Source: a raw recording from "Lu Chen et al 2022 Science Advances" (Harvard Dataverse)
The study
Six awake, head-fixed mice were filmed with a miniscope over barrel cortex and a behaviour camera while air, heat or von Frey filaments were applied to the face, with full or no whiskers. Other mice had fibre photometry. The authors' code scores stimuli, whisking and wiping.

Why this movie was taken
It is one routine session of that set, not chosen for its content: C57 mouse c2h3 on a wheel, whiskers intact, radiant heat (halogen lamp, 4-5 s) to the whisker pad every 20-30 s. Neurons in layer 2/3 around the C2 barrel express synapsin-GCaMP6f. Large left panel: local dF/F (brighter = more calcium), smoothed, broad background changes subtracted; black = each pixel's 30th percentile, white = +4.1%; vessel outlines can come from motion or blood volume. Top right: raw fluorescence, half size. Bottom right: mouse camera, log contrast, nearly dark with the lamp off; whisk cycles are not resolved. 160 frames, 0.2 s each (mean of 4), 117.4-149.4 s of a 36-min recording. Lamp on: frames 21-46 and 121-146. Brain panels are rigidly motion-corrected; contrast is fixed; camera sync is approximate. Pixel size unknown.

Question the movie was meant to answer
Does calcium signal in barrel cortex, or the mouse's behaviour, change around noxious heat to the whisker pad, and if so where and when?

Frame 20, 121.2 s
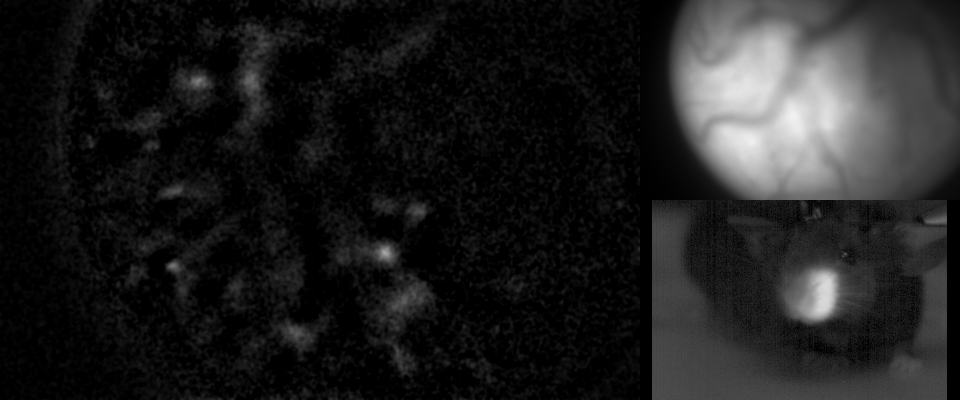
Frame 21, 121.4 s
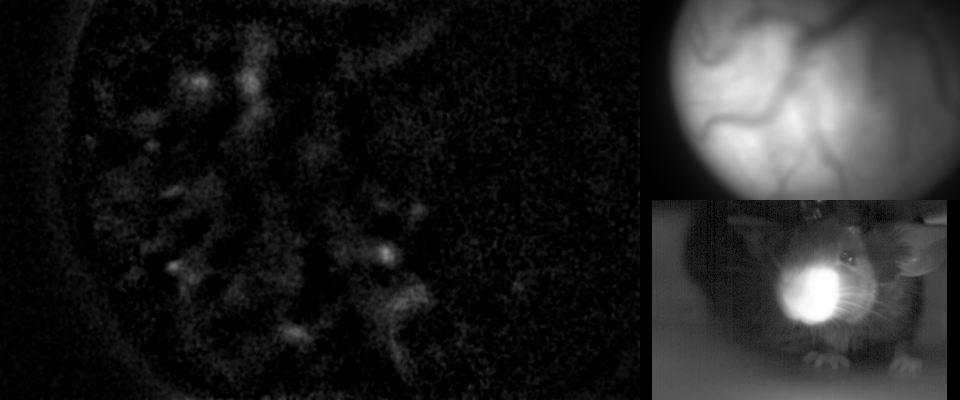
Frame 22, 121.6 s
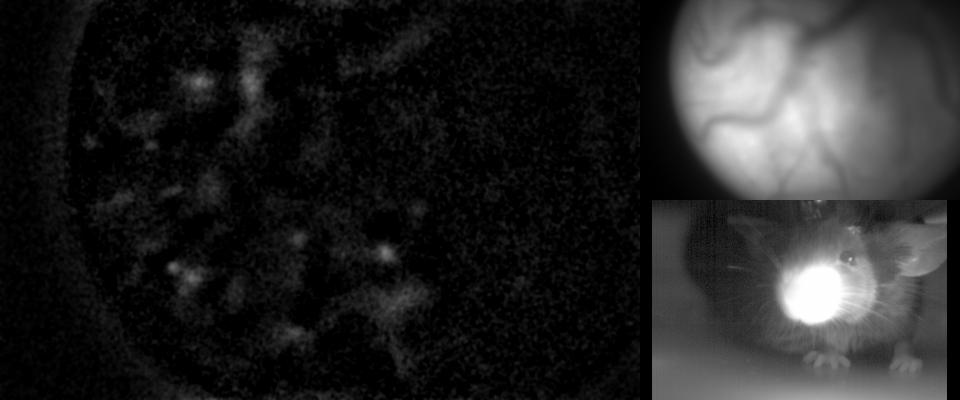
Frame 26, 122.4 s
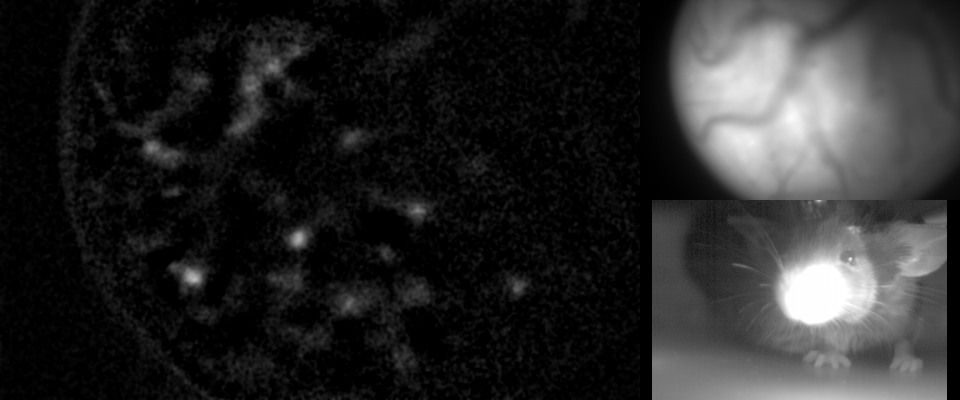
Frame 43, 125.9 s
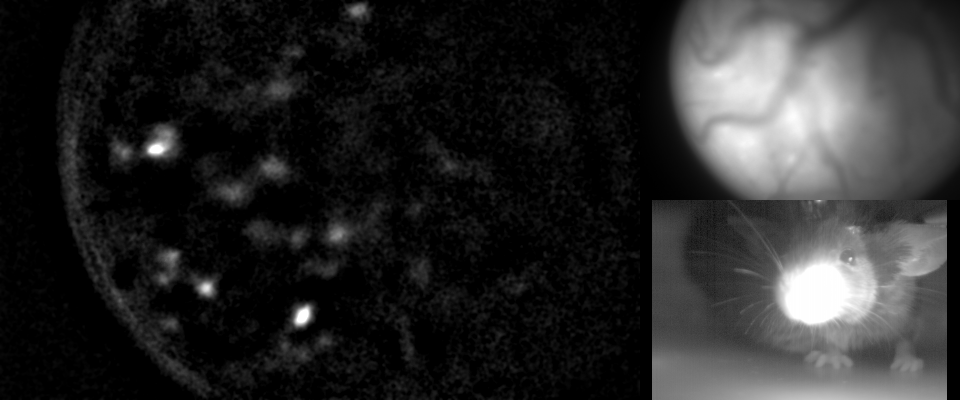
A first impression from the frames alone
One site appears to light up with most field-wide fluorescence swells. Seen: a spot at about the same position is visible near 118.2 s, 122.4 s and 130.5-133.7 s, faintly near 138.5 s, and saturates at 148.0-149.4 s. Each falls in or near one of the raw swells (118.6, 121.8-124.0, 129.3-130.5, 138.1-140.5, after 145.6 s). Lamp state differs between them: off, on, off, off, just after. Inference: this may be a strongly population-coupled neuron that follows cortical state rather than heat. Its amplitude varies widely and position was matched by eye, so neighbouring cells may be pooled.

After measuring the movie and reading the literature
A recurring bright spot is not specially state-coupled
A spot in mouse whisker cortex does brighten repeatedly, and loosely follows the overall brightness, but no more than many other spots do, and it does not follow the average activity of the other cells at all.

The decisive limit first: the whole-session test cannot be run, since only 32 s of 36 min is available. Within the clip, comparison with other cells goes against the claim that this site is a special follower of cortical state.

The spot itself is real. It recurs near (417, 210) and lifts raw fluorescence locally; registration is stable to 0.15 px. Five of eight raw-field swells have clear activity at the site. The two most prominent, at frames 34 and 116, draw 28 and 6 of 255. 'Most swells' is therefore literally fair but weak: lenient counting gives 7 of 8, against 5.3 by chance (p = 0.06), and 6 of 78 sites score 8 of 8.

Coupling to the raw field is present but not distinctive. Before the final surge r = 0.41, rank 12 of 54 compact sites; it beats every time shift, but 15 of 54 sites pass the same test at p < 0.05. It ranks 2 of 54 over the full clip. Against my reading, dropping the first lamp period also lifts it to 2 of 54; dropping frames 60-88 lowers it to 18 of 54. The rank is thus fragile in both directions.

Population coupling properly concerns other cells. With the mean of the other compact sites, this site's correlation is 0.00, rank 38 of 54. Clipping and background subtraction could weaken this number, but apply to all sites. Correlation with the raw field but not with cells leaves open shared neuropil, out-of-focus light or blood volume, a known miniscope concern (PMC6448874).

In the same mouse's trimmed-whisker session the matched site has field r = 0.13, rank 48 of 128, and cell-population rank 22 of 65. This is 0 of 1 replications; the other four movies cannot test this site.

The brightest event may have another source. Its centre lies 3-5 px above all seven early fits, while the raw field does not shift. Surge-related background could still bias the fits. The surge coincides with a posture change. Running is known to raise barrel-cortex activity (PMC6565743), but movement as the cause is untested here.

Broad diversity of population coupling is already described (PMC7224697; PMC6450901). The source paper could not be read. Nothing new remains.

Verdict: a real recurring spot with ordinary, partial field co-variation; the state-follower interpretation is not supported.

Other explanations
1) Strongly population-coupled neuron: ~5%. For: field rank 2/54 whole clip; 2/54 if frames 25-46 are dropped. Against: cell-population r=0.00, rank 38/54; field rank 12/54 pre-surge; second session.
2) Two sources pooled, the final event from a neighbour (compatible with the main account): ~60% as a component. For: 3-5 px step, all 7 early fits separate from all 4 late fits; raw shifts <=0.15 px; (386,235) moves only -0.5 px; the trimmed-session spot maps to about (419,207), near the late position. Against: (435,91) moves -1.7 px; surge background can bias fits; a broader structure adjoins the late spot; alignment is rigid.
3) Neuropil, out-of-focus or blood-volume fluctuation shared with the field: ~35% as main source of the pre-surge field correlation. For: correlation with raw field but none with other compact cells; rim and vessel-like positions lead the ranking (117,296: r=0.82). Against: ring correction leaves 0.41. Not separable from this excerpt.
4) Drift, focus or clipping producing the spot: <5%.
5) Heat-driven cell: cannot be decided with 2 lamp trials; means 28 and 1.

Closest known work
Nearest opened: PMC7224697 (passages), on population coupling, including that it is broad and measurable by calcium imaging, after Okun 2015. Same: the concept. Differs: model plus Allen visual-cortex data, many neurons. Nothing is left as new here.
PMC6450901 (opened, passages): rat motor cortex, high and low coupling coexist. Differs: spikes, another area.
PMC6565743 (opened, passages): running raises barrel-cortex L2/3 and L5 activity; a lead for the surge. Differs: tactile virtual reality.
PMC6448874 (opened, passages): miniscope traces need neuropil correction; relevant confound.
PMC13171287 (not opened, abstract): choristers and state in macaque V1/V4.
PMC9243138 (not opened, abstract): nociception in barrel and dysgranular S1.
Okun 2015: recalled id not open, not read.

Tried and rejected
Cannot be run: whole-session correlation (excerpts only), wheel speed or whisking (not given, not resolved). Run and against the finding: cell-population coupling, other-session check, comparison with all cells. Run and for it: shift surrogates over 1-143 and 1-120, but these are passed by 15 of 54 sites. Rejected: whole-clip r as evidence, since the last 17 frames raise it from 0.41 to 0.66. Positive control: the field measure finds r up to 0.82 in this clip and 0.88 in c2h6_heat_full; the cell-population measure has a 90th percentile of 0.44 here. Processing: the 30th-percentile floor, clipping at +4.1% and background subtraction distort amplitudes and can depress correlations, including r=0.00 with other cells; 0.2-s averaging cannot make second-long swells; excerpting ends mid-surge, so whole-clip r depends on the cut.

